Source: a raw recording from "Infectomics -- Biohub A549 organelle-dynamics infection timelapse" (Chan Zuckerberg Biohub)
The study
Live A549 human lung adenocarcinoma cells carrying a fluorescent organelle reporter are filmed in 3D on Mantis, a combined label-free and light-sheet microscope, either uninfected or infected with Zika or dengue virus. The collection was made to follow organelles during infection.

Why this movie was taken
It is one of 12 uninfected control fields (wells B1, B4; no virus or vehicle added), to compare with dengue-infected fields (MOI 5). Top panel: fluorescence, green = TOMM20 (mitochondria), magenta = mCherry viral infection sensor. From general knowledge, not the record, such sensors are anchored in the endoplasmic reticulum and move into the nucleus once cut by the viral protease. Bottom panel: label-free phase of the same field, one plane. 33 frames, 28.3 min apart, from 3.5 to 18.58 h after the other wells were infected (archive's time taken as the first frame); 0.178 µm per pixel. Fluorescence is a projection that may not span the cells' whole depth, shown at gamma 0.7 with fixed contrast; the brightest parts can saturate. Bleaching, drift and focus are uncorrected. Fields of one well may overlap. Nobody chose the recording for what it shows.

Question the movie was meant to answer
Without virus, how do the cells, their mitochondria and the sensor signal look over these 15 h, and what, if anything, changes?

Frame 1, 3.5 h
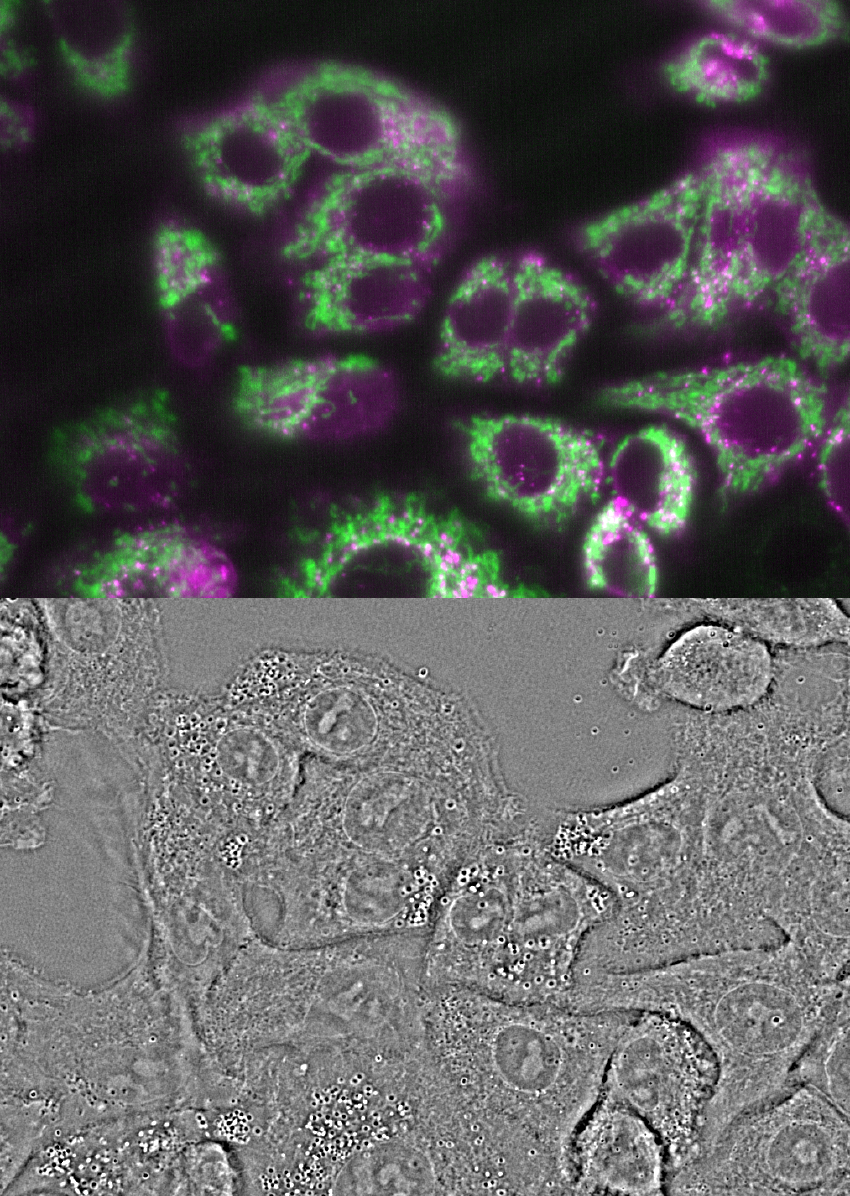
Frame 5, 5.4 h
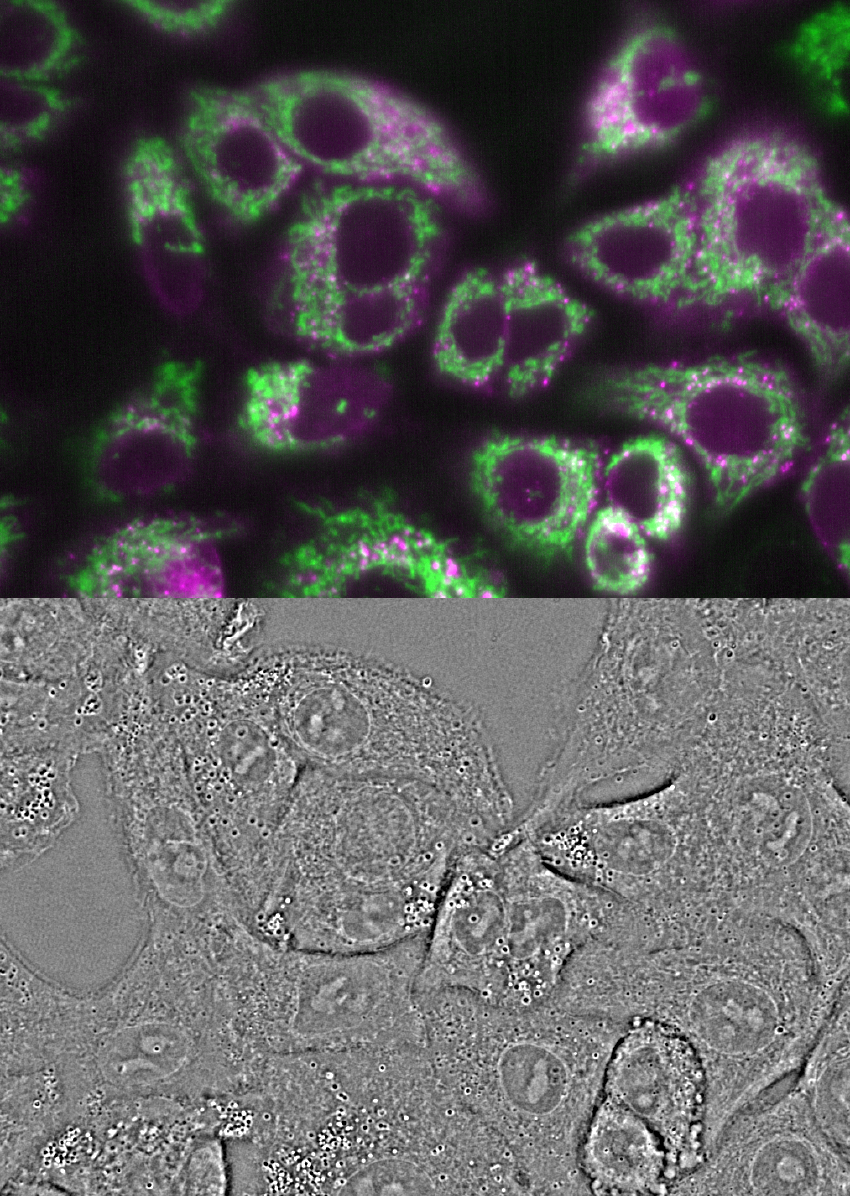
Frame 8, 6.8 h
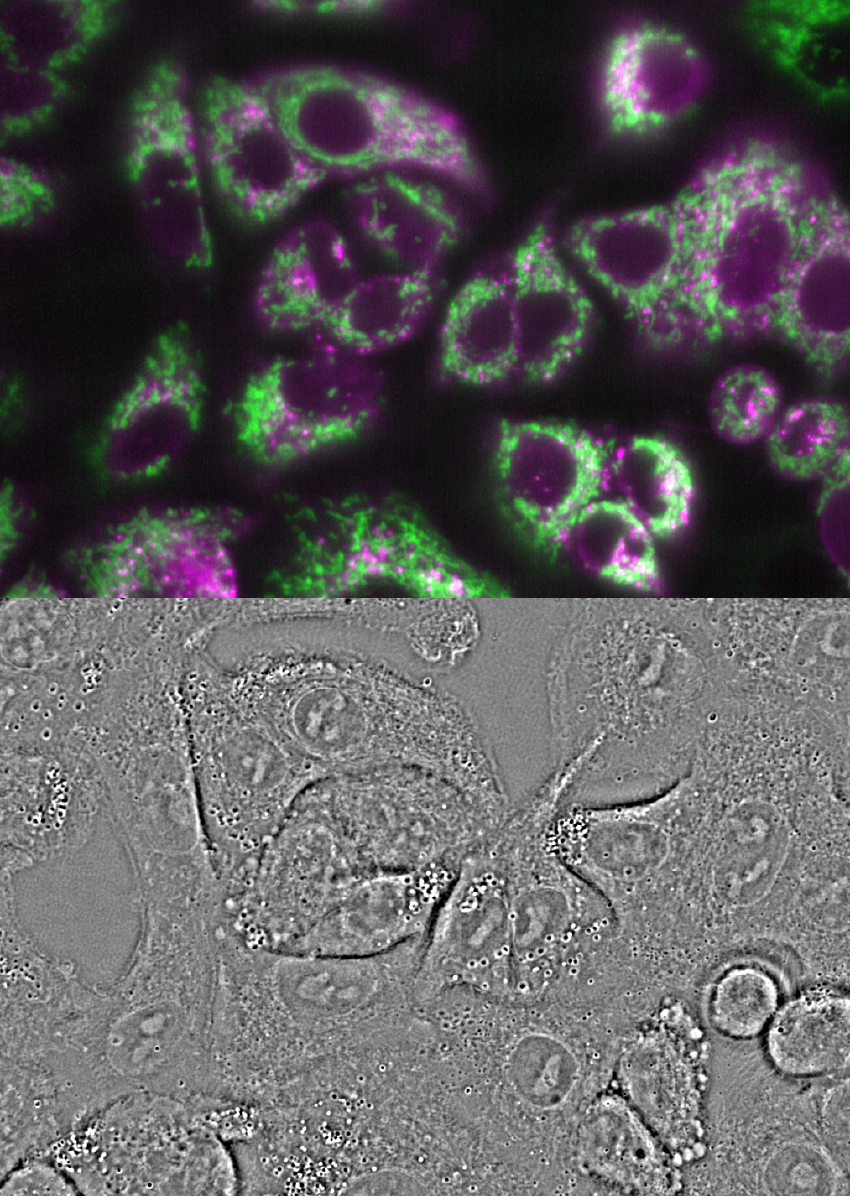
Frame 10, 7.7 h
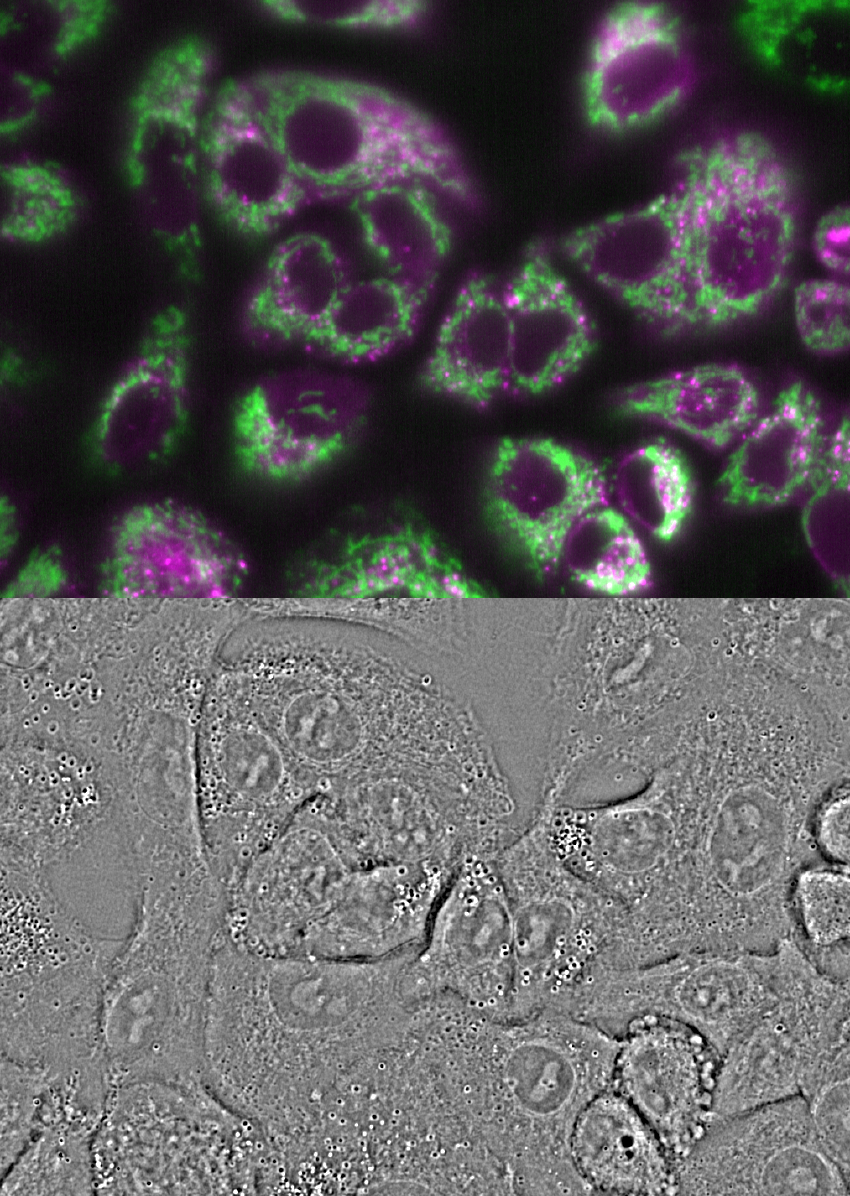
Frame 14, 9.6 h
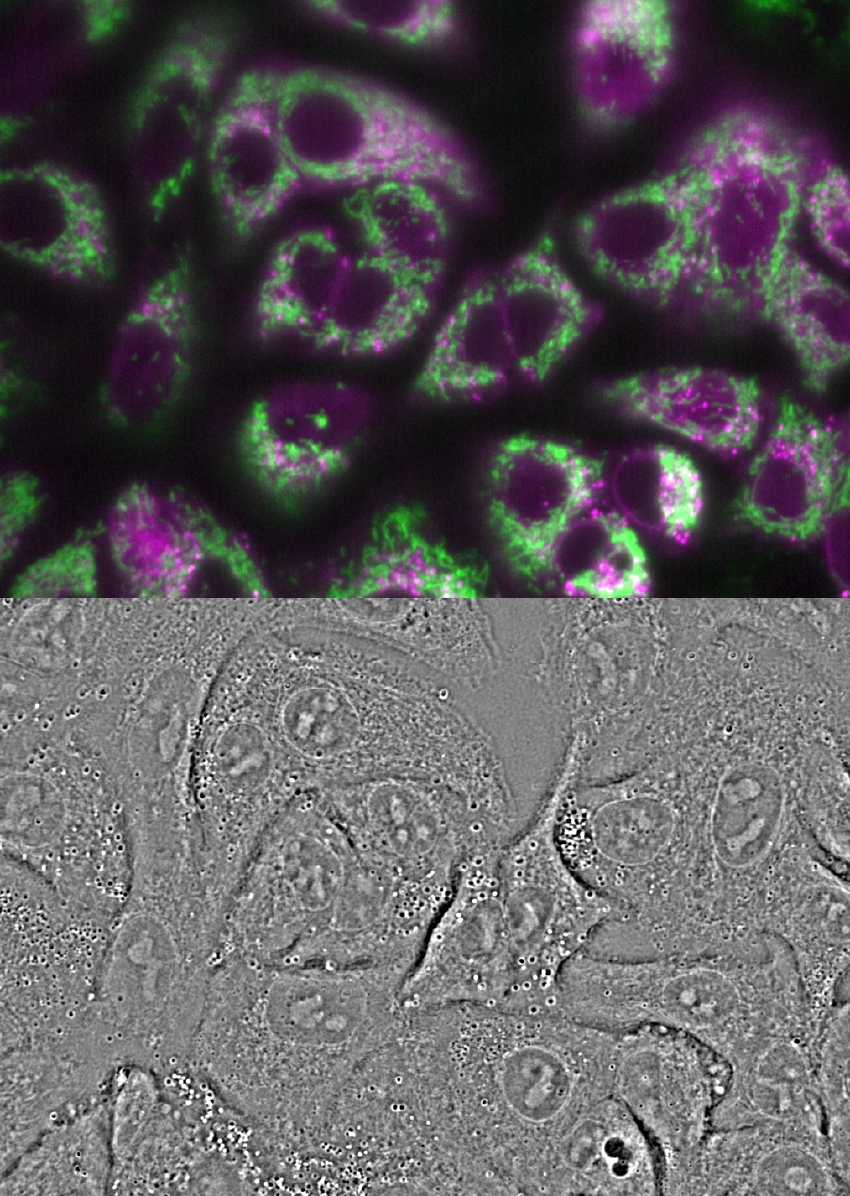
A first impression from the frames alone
A small group of mitochondria stays isolated within the nuclear outline for about 12 h and compacts into a bright focus. Seen: from 3.5 h a short TOMM20-positive element lies within this cell's nuclear silhouette, apart from the main network. It appears as one or two grains at 4.4-5.4 h, several fragments at 6.8 h, a curved tubule at 7.7-8.2 h and a star with short radiating tubules at 8.7 h. From about 9.2 to 14.8 h it is a compact bright dot, sometimes with a tail, and a remnant persists to about 16.7-17.2 h. Most neighbouring nuclei are clear. The notes do not mention it. Inference: these mitochondria may be trapped in a nuclear invagination or groove, or held over the nucleus by an organising centre such as the centrosome, which would fit the radiating tubules. Being cut off from the network could let the same few organelles be followed as they fuse or condense. Mitochondria lying in thin cytoplasm above or below a flat nucleus are the plainest alternative.

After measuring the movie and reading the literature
Mitochondria parked at one spot on nucleus
In one uninfected human lung cancer cell, a small clump of mitochondria was found again and again for about 14 hours at nearly the same spot beside the nucleolus as the nucleus moved and turned, though the film cannot show whether it sat in a pocket of the nucleus or only on its surface.

First, what is missing. The decisive tests, a z-stack with envelope and centrosome labels, cannot be run on these files. The fluorescence is a projection, so mitochondria above or below the nucleus would also appear inside it. Projection can therefore produce 'within the nucleus'. It does not by itself explain a position that keeps returning in nuclear coordinates. The phase-dark notch comes from averaged single-plane images, and alignment between the channels was not checked.

What is seen: a small TOMM20-positive body apart from the one-sided network. I followed the nucleus by its nucleoli in the label-free channel, then located the brightest green spot without a prior position. It lay within 1 µm of one nuclear position in 27 of 33 frames while travelling over 20 µm across the image. The nucleus turned about 28 degrees and the spot's bearing turned with it (slope 1.04, 28 frames). That fit used frames already near the site, which favours a slope of 1, and correcting for rotation reduced scatter only modestly. Following the nucleus's travel is well supported; turning with it is likely.

The first reader's account needs changing. The fixed focus begins at frame 3 and is still there at the end. It does not condense steadily, and tubules at times reach the main network. Brightness depends on focus and projection depth. Whether the same organelles remain is untested.

One further cell, in a dengue field, held its spot in 12 of 12 frames before dividing, after the search window was recentred. A third candidate gave 4 of 11. A comparison nucleus crossed by many mitochondria gave 3 of 24, a weak control because the brightest one can switch. So the claim covers two cells, and no frequency can be given.

The best explanation is a groove, pocket or invagination of the nuclear envelope beside the nucleolus (about 50%, inferred). A centrosome tied to the envelope is the main rival, suggested by radiating tubules at frame 12. The sensor gives no distinctive rim.

No paper accompanies the record. The nearest work I opened, PMC9243388, reviews invaginations that abut nucleoli and are stable in interphase; PMC7140638 shows mitochondria in nuclear invaginations of heart muscle by electron microscopy. What is left as new is only the hours-long live tracking of mitochondria at one nuclear position in two cells. The original stacks would show whether this is a pocket.

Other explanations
1. Centrosome or other organising centre at the nuclear surface: star with radiating tubules at frame 12; it would also follow translation, and could co-rotate if tied to the envelope. Against: most mitochondria lie elsewhere and radiating shapes are rare. No marker. About 20%.
2. Thin-cytoplasm mitochondria above or below the nucleus, not held: predicts wandering relative to the nucleus, against 27 of 33. The comparison nucleus (3 of 24) is a weak control, as it has many bright mitochondria and the brightest can switch. About 15%.
3. Contact or tether on a flat envelope, or a surface dip too shallow to call a pocket: inseparable without z. About 12%.
4. Mitochondria free in nucleoplasm: connecting tubules argue against. About 2%.
5. Imaging artefact (hot pixel, repeated frames, bleed-through): moves with the cell and changes shape; frames all differ. About 1%.
Whole-cell rotation carrying spot and nucleus together was not measured.

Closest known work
Nearest opened: PMC9243388, a review of nuclear invaginations. Same: double-membrane invaginations associate with nucleoli and, by GFP-lamin live imaging, are highly stable in interphase; its reference list has Lui 2003 on HeLa nuclear tubules 'with the involvement of mitochondria' (title only, not read). Differs: the passages read do not follow mitochondria at one site over time.
PMC7140638 (opened): mitochondria in nuclei and invaginations of heart muscle cells by electron microscopy; it states that light microscopy could not tell invaginated mitochondria from nucleoplasmic ones, the same limit as here. Differs: cell type, static.
Not opened, abstracts only: PMC6929123, PMC5547041 (invaginations form in interphase); PMC13419819 (mitochondria-nucleus contact sites under stress).
Left as new: only the hours-long tracking of mitochondria in nuclear coordinates, in two cells.

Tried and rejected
Against or empty: C_4_000000 candidate 4 of 11; first run on the C_4_001001 cell 3 of 12 from a misplaced window; population screen by image-coordinate tracking returned mostly mitochondria at cell edges and splits tracks, giving no frequency; sensor rim absent; B_4_002001 cell with a nuclear spot divides by frame 2; B_4_000001 cell with mitochondria over its nucleus shows changing positions by eye. A check used a prior location, replaced by a check. A second group in C_4_001001 was viewed but not registered.
Needed and not possible here: z-stack, envelope, DNA and centrosome labels, photoactivation. Not done, and no calls remain: co-rotation in the second cell, unselected slope fit, registration of many nuclei, check of alignment between phase and fluorescence.

